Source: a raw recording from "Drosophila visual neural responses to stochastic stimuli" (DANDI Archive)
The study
The authors image neurons of the motion-detection circuit in the optic lobe of living fruit flies by two-photon microscopy while the flies view visual stimuli. They alter ion channel expression in single cell types to ask how the timing of excitatory and inhibitory inputs to the direction-selective T4 and T5 cells sets the speed tuning of motion detection.

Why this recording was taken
It is one of many, collected to compare responses of manipulated and control neurons; this clip was not chosen for any event. The female fly carries RNAi against the potassium channel slowpoke in Mi1, a medulla neuron that excites T4. Mi1 expresses GCaMP6f (brighter when calcium rises). One grey fluorescence panel; no structure is labelled. 195 frames cover 0 to 59.69 s, about 0.31 s apart, each the average of 4 raw frames, so faster changes are blurred. Times assume 13 Hz imaging (the series header says 3 Hz, taken to be an error). Frames appear already motion-corrected, which can leave black margins and jumps; light smoothing, fixed contrast, no bleaching correction. Scale is not recorded; orientation may be rotated or mirrored. The session used visual stimuli, but what was shown during this clip is not stored. Horizontal stripes or uniform flicker are probably stray stimulus light.

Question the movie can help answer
Does calcium fluorescence in these Mi1 neurons change during the clip, and if so where, when and how uniformly?

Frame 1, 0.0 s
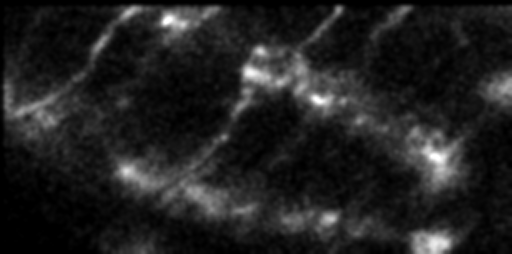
Mi1 is a columnar medulla neuron, with roughly one cell per column and so one per point in visual space. From other work, its cell body lies in the medulla cortex and its axon runs inward, arborising around layers M1, M5 and M9-10. The glutamatergic lamina neuron L1 is a major input; brightening quiets L1, Mi1 depolarises and calcium enters, although this ON response needs GABAergic as well as glutamatergic inhibition and survives loss of the glutamate-gated chloride channel from Mi1 alone [PMC6845231]. Its cholinergic terminals then excite T4 dendrites in M10. Slowpoke is a calcium-activated potassium channel that helps repolarise membranes, so its knockdown might alter the size or duration of Mi1 responses and thereby the timing of T4's excitation. That is the study's question; this clip alone, without a control, cannot show it.

Here GCaMP6f outlines thin axons running between two bands of knobbly arbors. One axon leaves a compact, looped arbor and crosses a dim zone to the opposite band. The bands are probably two medulla layers, though I can't say which, and the dim zone is probably neuropil where Mi1 branches little. The arbors are brighter than most of the axon shafts, but unevenly so; expression, membrane density and focus could explain this as well as resting calcium. One frame sets a baseline, not an activity level.

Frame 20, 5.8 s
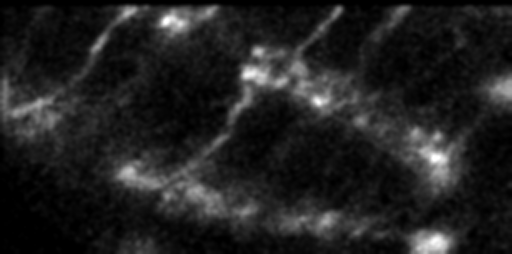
The Mi1 cells hold their calcium roughly steady over these six seconds: most arbors in both bands stay within about 3% of where they began, with no rise shared along either band and none that starts in one arbor and spreads down its axon. The bright knob is about 5% lower, a change its neighbours don't share. The brightest arbors stay the brightest, which suggests that much of the unevenness reflects fixed differences in expression, membrane density or depth, though steady differences in resting calcium would look the same.

The small changes are mixed in direction. At 5.8 s the axon between the bands looks sharper, while part of its looped arbor and a spot in the opposite band look fainter, and a neighbouring axon seems to lose a stretch of its shaft. So few photons come from processes this thin that counting noise alone redraws them from frame to frame, so these need be neither calcium entry nor brain movement.

Mi1 is probably getting no strong, sustained drive here, but small or sub-second responses could be missed, so this says nothing yet about the slowpoke knockdown.

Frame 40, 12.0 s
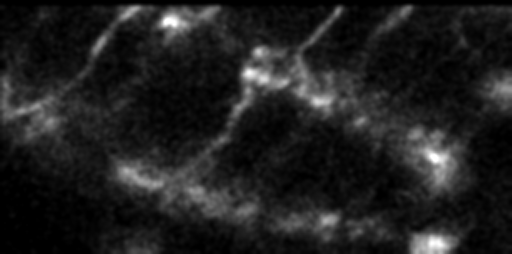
Mi1 fluorescence shows no response-like change by 12.0 s, but it has begun to sag: both arbor bands are about 4% dimmer than at the start, the knob about 9%. The loss is slow and shared, so bleaching, a slow change in depth or a gently falling resting calcium would all fit. No axon brightens together with its own arbors. The brightest arbors keep their rank, which strengthens the case that most of the unevenness is fixed.

The axon entering the first band can be seen running past the looped arbor toward the bright knob beside it, a link that also showed near 6.8 s. It lies in the same place each time, so it is probably a stable branch that single frames capture unevenly. The blurring at the far end of the axon between the bands, and the sharpening and fading of the axon at the edge of the field, are likewise close to the scatter expected from the few photons such thin processes give.

Mi1 is probably near a steady baseline, although weak or brief responses in single columns could be hidden by this noise and by frame averaging.

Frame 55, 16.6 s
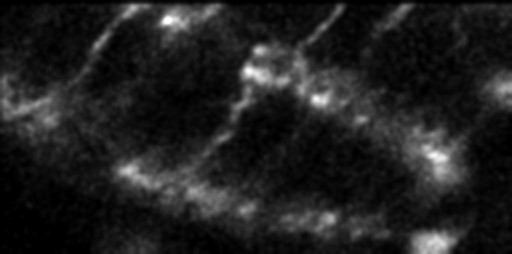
Mi1 shows no response through 16.6 s: both arbor bands are now about 5% below their starting brightness, a slow shared loss rather than an event, and nothing brightens and travels from one band to the other. The brightest arbors hold their places again.

Around 16.0 s the axon from the looped arbor can be followed in a smooth curve to the brighter arbor at the end of the opposite band, suggesting that this arbor belongs to the same cell; overlap in depth could mimic the join. A second, fainter strand runs beside the far half of this shaft and heads for the neighbouring arbor, so the axon may branch there or pass close to another cell. The patchiness at 16.6 s, and the gap before the arbor at the edge of the field, are not matched in the attached arbors and are about as large as photon noise makes them.

A fainter process crosses the dim zone alongside. It is probably a neighbouring column's Mi1 axon lying mostly outside the focal plane, constantly present but so dim that it drops out of single frames. Its coming and going should not be read as activity.

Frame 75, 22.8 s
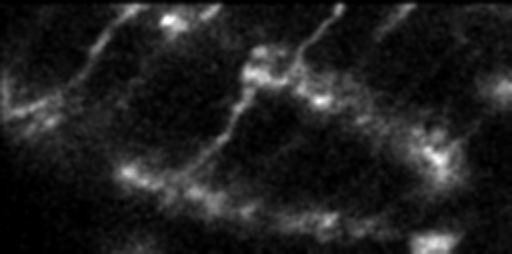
Mi1 keeps dimming slowly through 22.8 s, with both arbor bands now 6-7% below their starting level, but nothing rises or decays like a response, and the brightest arbors only flicker. If a stimulus is on, these cells are either responding weakly or too briefly to see here.

The anatomy is clearer, though. By 22.8 s the axon entering the first band can be seen to meet a fork-like junction, with one arm toward the looped arbor and the other toward the bright knob. Together with the axon leaving the loop, this suggests one Mi1 cell that enters, branches in this layer and continues to the next, so loop and knob may share one calcium signal; two cells overlapping in depth could look the same. The outgoing shaft gains contrast over these twenty seconds while the arbors lose it. Bleaching or falling calcium alone would not do that, so the focal plane has probably crept slightly toward this shaft. Its link to the bright end arbor remains tentative, because a fainter strand beside it runs to the neighbouring arbor.

A thin process beside the large arbor farther along the first band shows well at 21.8 s; it is probably a stable neurite near the limit of what one frame can detect.

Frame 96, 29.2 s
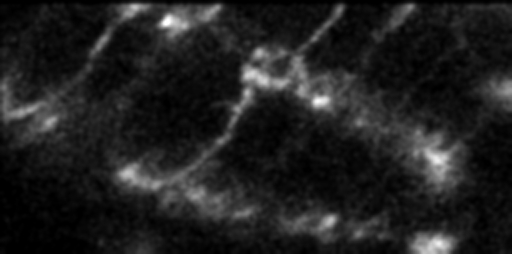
Mi1 still gives no visible response by 29.2 s, even though the light reaching the detector changes: near 26.8 s the dark tissue outside the arbors becomes slightly brighter and stays so. This is probably stray light from a display coming on, though the stimulus isn't recorded. Neither band steps up with it. Both continue their slow decline, to 8-9% below the start, and the large arbor follows rather than building and decaying like a GCaMP6f transient. A one-frame dip in the looped arbor at 25.8 s is not followed by the end arbor.

The wiring I called tentative looks stronger. From 27.1 s the axon leaving the looped arbor curves smoothly into the bright end arbor of the opposite band, while the faint strand beside it weakens, so shaft and end arbor probably belong to one Mi1 cell and should share its signal. Both bands also shift slightly in position around this time, so a small movement of the brain probably helped. A short side twig shows on this shaft at 24.9 and 29.2 s, more likely a stable branch than new growth.

Another axon outside the first band can be followed farther toward it at 24.9 s. It is probably a neighbouring column's input shaft.

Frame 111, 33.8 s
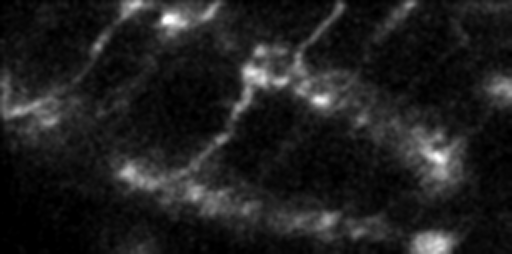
Mi1 gives no transient response through 33.8 s: the large arbor, the bright knob and the looped arbor flicker, but none builds and decays over several frames. Both bands do sink together, by now 9-11% below the start, with the large arbor down about 12%, the loop about 6% and the outgoing shaft not at all. Such slow loss could come from bleaching, but bleaching alone should not spare the shaft, so a creeping focal plane probably contributes; a slow fall in resting calcium isn't excluded.

A thin process on the outer side of the large arbor shows well at 31.4 s, where it reaches the arbor's bright core, and is hard to see at 33.8 s without the arbor dimming. Its visibility in any one frame depends largely on photon noise. It is probably that column's incoming Mi1 axon, the counterpart of the shaft entering the looped arbor, though a passing neurite could look similar.

The outgoing shaft looks beaded at 33.8 s and blurs as it meets the opposite band between the end arbor and its neighbour. A fainter strand alongside still runs toward the neighbour, so the shaft may feed the end arbor, the neighbour, or both.

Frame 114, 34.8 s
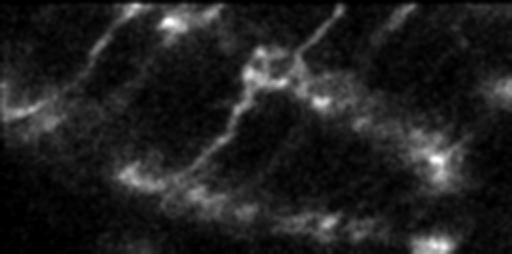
Mi1 fluorescence does not change measurably over this second. The looped arbor, bright knob and large arbor keep their brightness, and the opposite band doesn't follow any of their small fluctuations, so there is no sign of a response shared within a cell or across columns.

The thin process on the outer side of the large arbor can again be followed to its bright core at 34.8 s. Its repeated appearance in exactly the same place fits a stable neurite, and modestly supports it being that column's incoming Mi1 axon. The fork where the other incoming axon meets the first band also looks more continuous, with one arm joining the loop by 34.5 s. This favours one cell supplying both loop and knob, though overlap in depth remains possible.

The faint neighbouring process in the dim zone also shows slightly better at 34.8 s. These thin links sharpen without their arbors brightening, so calcium entry is an unlikely cause; noise accounts for most such changes, and the small back-and-forth movement of the tissue at this time may add to them.

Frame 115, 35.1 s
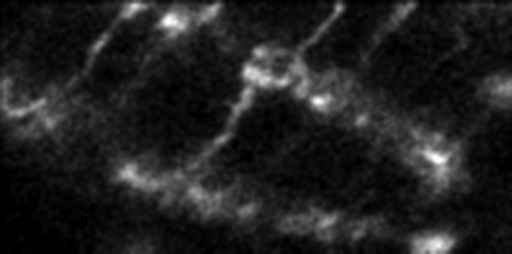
Mi1 calcium shows no clear change over this single 0.3 s step: the looped arbor, bright knob and large arbor stay about as bright, and the opposite band does not follow with any rise or fall. GCaMP6f could begin to report a response this quickly, but calcium entry would not remove some processes while revealing others.

That is what seems to happen here. The thin process beside the large arbor and the faint one in the dim zone nearly vanish, the axon at the edge of the field loses its join to its arbor, and the axon outside the first band can be followed farther inward. The loop looks more like a closed ring meeting the fork. Remodelling this fast is implausible, and the strand inside the loop has a fixed place over longer stretches of the clip so far, so one frame's photon noise, with perhaps a slight movement of the tissue, is the likeliest reason these branches look different.

The ring still fits one cell supplying the loop, but the fork's link to the bright knob is no clearer.

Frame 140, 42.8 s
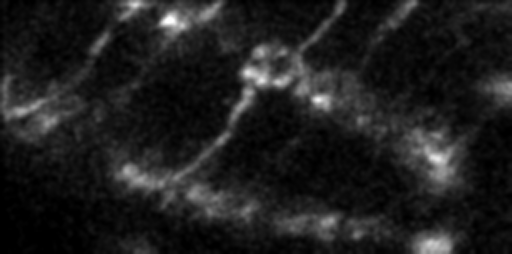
Mi1 still shows no response through 42.8 s. The looped arbor, bright knob and large arbor flicker without building or decaying over a few frames, while both bands keep sinking slowly and together, to 12-14% below their starting level. The outgoing shaft and the loop lose least. Any visual drive remains too weak or brief to show, and the decline is too slow to be one.

The wiring becomes clearer. At 37.5 and 38.8 s the incoming axon's second arm runs down almost to the bright knob, so loop and knob more likely belong to one Mi1 cell. The outgoing shaft curves into the end arbor at 38.8, 40.3 and 42.8 s, and the fainter strand beside it has weakened while the shaft has not. The end arbor is therefore the likelier main target, though a branch to the neighbour isn't excluded. This opposite drift of two strands lying side by side points to a slow change in depth.

The axon at the edge of the field rejoins its arbor by 36.3 s, and the process beside the large arbor shows at 38.8 and 41.5 s. Their arbors don't brighten with them, so these are probably stable neurites near the limit of single-frame detection.

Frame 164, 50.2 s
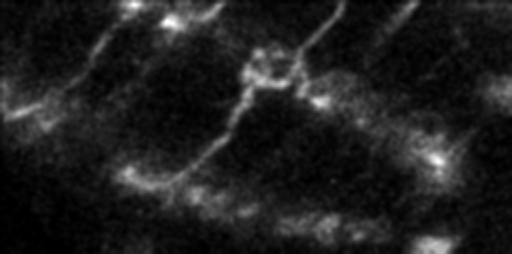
Mi1 fluorescence has sunk further by 50.2 s, with the first band about 13% and the opposite band about 16% below the start, and still no transient stands out. The loop's brightest swellings at 42.8 s look more even at 50.2 s, but the loop as a whole is nearly unchanged over these seven seconds, so this gives no sign of a calcium decline confined to it. The steady loss in nearly all arbors fits bleaching combined with a slow change in depth, though a slow fall in calcium is not excluded.

The view at 50.2 s suggests how this cell is built. The incoming axon splits at the fork: one arm runs into the loop's lower rim and on into the outgoing shaft, while the other descends almost to the knob. The lower rim is therefore probably the main axon itself, with the rest of the loop and the knob as side branches in this layer. From 47.7 s the shaft also curves smoothly into the end arbor, adding support for that target.

The process outside the large arbor shows at 46.5 and 50.2 s without its arbor brightening, again fitting a stable neurite.

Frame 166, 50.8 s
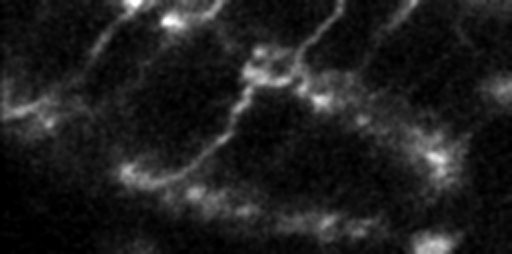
Mi1 fluorescence does not change measurably over this 0.6 s. The bright knob is marginally stronger at 50.5 s and back by 50.8 s, with no matching change in the loop or outgoing shaft, so this is flicker rather than a response.

The incoming axon's path into the loop's lower rim looks looser at 50.5 s and smooth again at 50.8 s, which is compatible with the rim being part of the main axon but does not test it. The arm toward the knob stays visible but joins the fork less distinctly.

The neighbouring axon outside the first band can now be followed almost to the hazy arbor beside the knob. That arbor is therefore probably the next column's Mi1 terminal in this layer, and because the knob sits on its edge, assigning the knob to the loop's cell is less secure than I implied.

The process beside the large arbor sharpens, then nearly vanishes, while the edge axon loses its join to its arbor. Changes this quick and unrelated are what photon noise produces in such thin processes, so they say little about calcium or movement.

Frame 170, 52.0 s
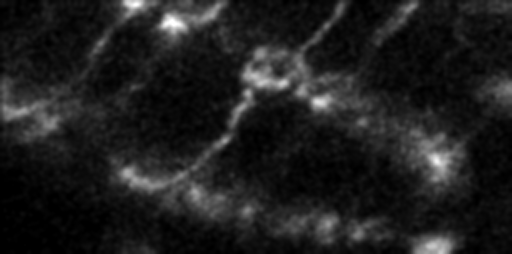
Mi1 sits at its dimmest so far by 52.0 s, with the large arbor and the opposite band 17-20% below the start, and still shows no transient. The loop's lower rim looks fuller at 51.4 s and then resolves into thinner strands, but the outgoing shaft, knob and end arbor show no matching rise and fall, so this is no brief calcium signal.

The loop looks less like a simple ring at 51.7 and 52.0 s, when a strand crosses its interior and leaves two small gaps. The same strand and gaps recur in the same place through the clip so far, so it is probably a stable branch that single frames show unevenly, and the loop a small tangle of twigs around the main axon.

The incoming axon at 52.0 s runs more clearly down the loop's side toward the knob, while its join to the lower rim is less distinct. That supports the knob arm again but leaves the rim's role as main axon provisional. After blurring at 51.1 s, the outgoing shaft again curves into the end arbor.

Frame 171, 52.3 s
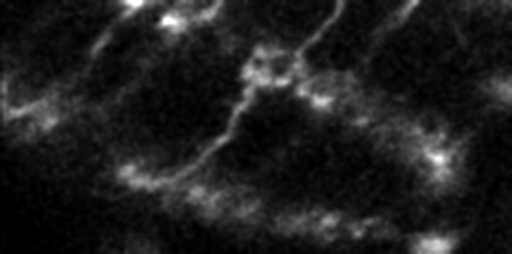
Mi1 fluorescence stays at its low level over this 0.3 s step. The lower rim of the loop looks slightly weaker, but the outgoing shaft attached to it doesn't dim and the knob and end arbor hold steady, so this is within the usual flicker.

The outgoing shaft, which at 52.0 s looked pinched where it left the loop, now joins it without a break, close to where the strand crossing the interior meets the lower rim. That strand persists, supporting a stable branch. The rim also looks narrower nearer the incoming axon. The main axon could therefore run along the rim, as I suggested, or partly through the crossing strand; one optical slice can't decide.

The faint process in the dim zone shows better while the edge axon loses the stretch before its arbor. Such changes are about as large as photon noise makes them in processes this dim, so a single step gives no evidence for either calcium entry or movement.

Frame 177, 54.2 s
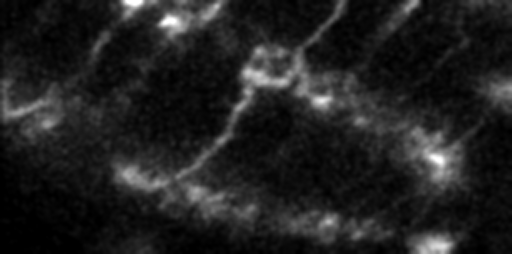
Mi1 fluorescence now rises in both arbor bands together, the first shared increase in the clip. After 52.3 s the long decline reverses, and by 54.2 s the large arbor is about 12% brighter, with the opposite band climbing alongside it. The looped arbor gains only about 4%, and the arbor at the edge of the field hardly changes. Because fluorescence comes back, bleaching cannot be the whole story of the earlier loss. A slow calcium rise would look like this, but so would a change in how well light reaches this part of the brain. The two bands climb together, with no sign of a signal travelling down the axons.

The loop's lower rim is continuous at 54.2 s, from the incoming axon's side to the outgoing shaft. This favours the rim over the crossing strand as the main axon, though a single slice still can't settle it.

The process outside the large arbor is distinct at 54.2 s and now brightens along with its arbor. A second thin process, roughly parallel to it and farther out, points toward the first band, perhaps another column's Mi1 axon. Faint lines below the large arbor may include its outgoing shaft, but they are too weak to trace in one frame.

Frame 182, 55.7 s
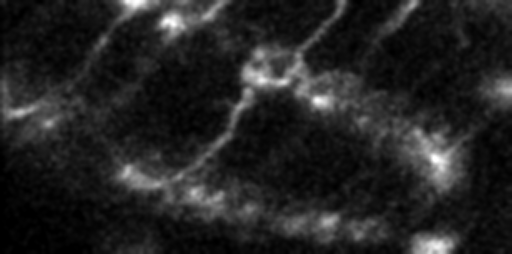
Mi1 fluorescence keeps climbing in both bands. By 55.7 s the large arbor is about a fifth brighter than at 52 s, and the first band as a whole is back near its starting level. The rise is graded: close to nothing at the edge axon, a few percent in the looped arbor and end arbor, and 15-20% in the large arbor and the part of the opposite band nearest it. Axons and dim tissue between arbors gain about as much as the arbors near them. A visual response should differ between columns and follow single cells, so this smooth gradient favours a change in depth or light path as the brain moves. The branches keep their outlines, however, which a simple refocus would not predict, so a slow calcium rise across columns remains possible.

The bright knob shares the rise, with flicker on top at 54.5 and 55.1 s. The hazy arbor beside it resolves near 55.1 s into strands around small gaps, one bordered by the knob. It is probably a tangle of twigs like the looped arbor. The incoming axon's fork still sends an arm to the knob's near side, so the knob could belong to either cell, or mark where two columns' branches overlap.

The neighbouring axon again reaches almost to the hazy arbor.

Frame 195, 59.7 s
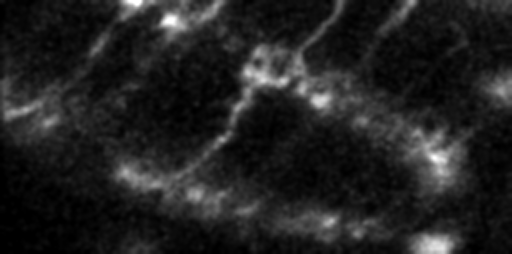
Mi1 fluorescence levels off near 56 s, stays high for about two seconds, then slips by a few percent in both bands before 59.7 s. It ends with the first band a few percent below its starting level, the opposite band somewhat lower and the end arbor about 11% down. The late rise has thus outlasted a single GCaMP6f transient, again without spreading from band to band. Whether it reports calcium or a change in depth or light path stays open.

The outgoing shaft shows a brighter swelling at its bend at 56.9 and 57.8 s, but not at 57.5 s between them. It doesn't travel, and neither the loop nor the end arbor follows, so noise is likelier than local calcium entry.

A thin, hooked process outside the first band can be traced toward the stretch between the hazy and large arbors. It lies where the outer process showed at 54.2 s, so it is probably a stable neurite, perhaps another column's incoming axon.

Over the whole minute, then, I see stable Mi1 branches that dim slowly, recover late and show no response confined to a column. Small or sub-second responses remain possible, and the effect of slowpoke knockdown can't be judged without controls and stimulus timing.

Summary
Mi1 neurons pass brightness signals inward: brightening quiets L1, Mi1 depolarises as inhibition lifts (through glutamatergic and GABAergic routes together [PMC6845231]), and calcium entering its terminals drives transmitter release onto T4. From other work, slowpoke channels help repolarise membranes, so losing them might change the size or duration of Mi1 signals.

Here GCaMP6f shows thin Mi1 axons joining two bands of arbors, probably two medulla layers. Both bands dim slowly and together, by 13-16% at 50 s, then brighten together from about 52.3 to 56 s and slip slightly by 59.7 s. No signal travels from one band to the other. The branches themselves are stable: the incoming axon's fork, the strand crossing the loop, the outgoing shaft's curve into the end arbor and the hooked outer process recur in the same places. Their coming and going in single frames is mostly photon noise, with small tissue movements and a slow drift in depth that favours the outgoing shaft.

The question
The movie answers partly. Fluorescence does change. It falls slowly, unevenly across arbors, to a low near 52 s. It then rises over about four seconds, by close to nothing at the edge axon, about 6% in the looped and end arbors, and 15-20% in the large arbor and the part of the opposite band nearest it. Axons and dim tissue rise about as much as the arbors near them, so the gradient follows position rather than cells. That favours a change in depth or light path, but the branches keep their outlines, so a slow calcium rise isn't excluded. Bleaching may add to the fall but cannot explain the recovery. Near 26.8 s the background steps up, probably stray stimulus light, and neither band responds visibly. No arbor shows a transient above its frame-to-frame scatter, about 1.5% in the large and looped arbors and 4% in the knob. In another slowpoke-knockdown fly of this dataset, arbors and axons vary by tens of percent, so responses of that size would have been obvious here. Weaker or sub-second ones could be missed. Without stimulus timing or matched controls, nothing follows about slowpoke.

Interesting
First, the late rise is shared by both layers and graded across columns. It could be a slow change in Mi1's resting calcium, perhaps with the fly's state, or the brain moving in the light path. I lean toward movement, with modest confidence; a calcium-insensitive marker in the same cells, imaged together with the fly's behaviour, would decide.

Second, the looped arbor consists of strands around small gaps, with the main axon probably running along its lower rim, and the bright knob appears linked both to the fork and to the hazy neighbouring arbor. Adjacent columns' branches may meet there. I'm fairly sure of the strands and unsure of the link, since depth overlap looks the same; labelling single Mi1 cells in different colours would test it.

Third, the knob and the large arbor's core stay brighter than their surroundings throughout. This could mean dense membrane, more indicator or higher resting calcium. The persistence is clear, the cause unknown; taking the ratio to a membrane marker would separate calcium from the other two, and control flies would show whether slowpoke matters.

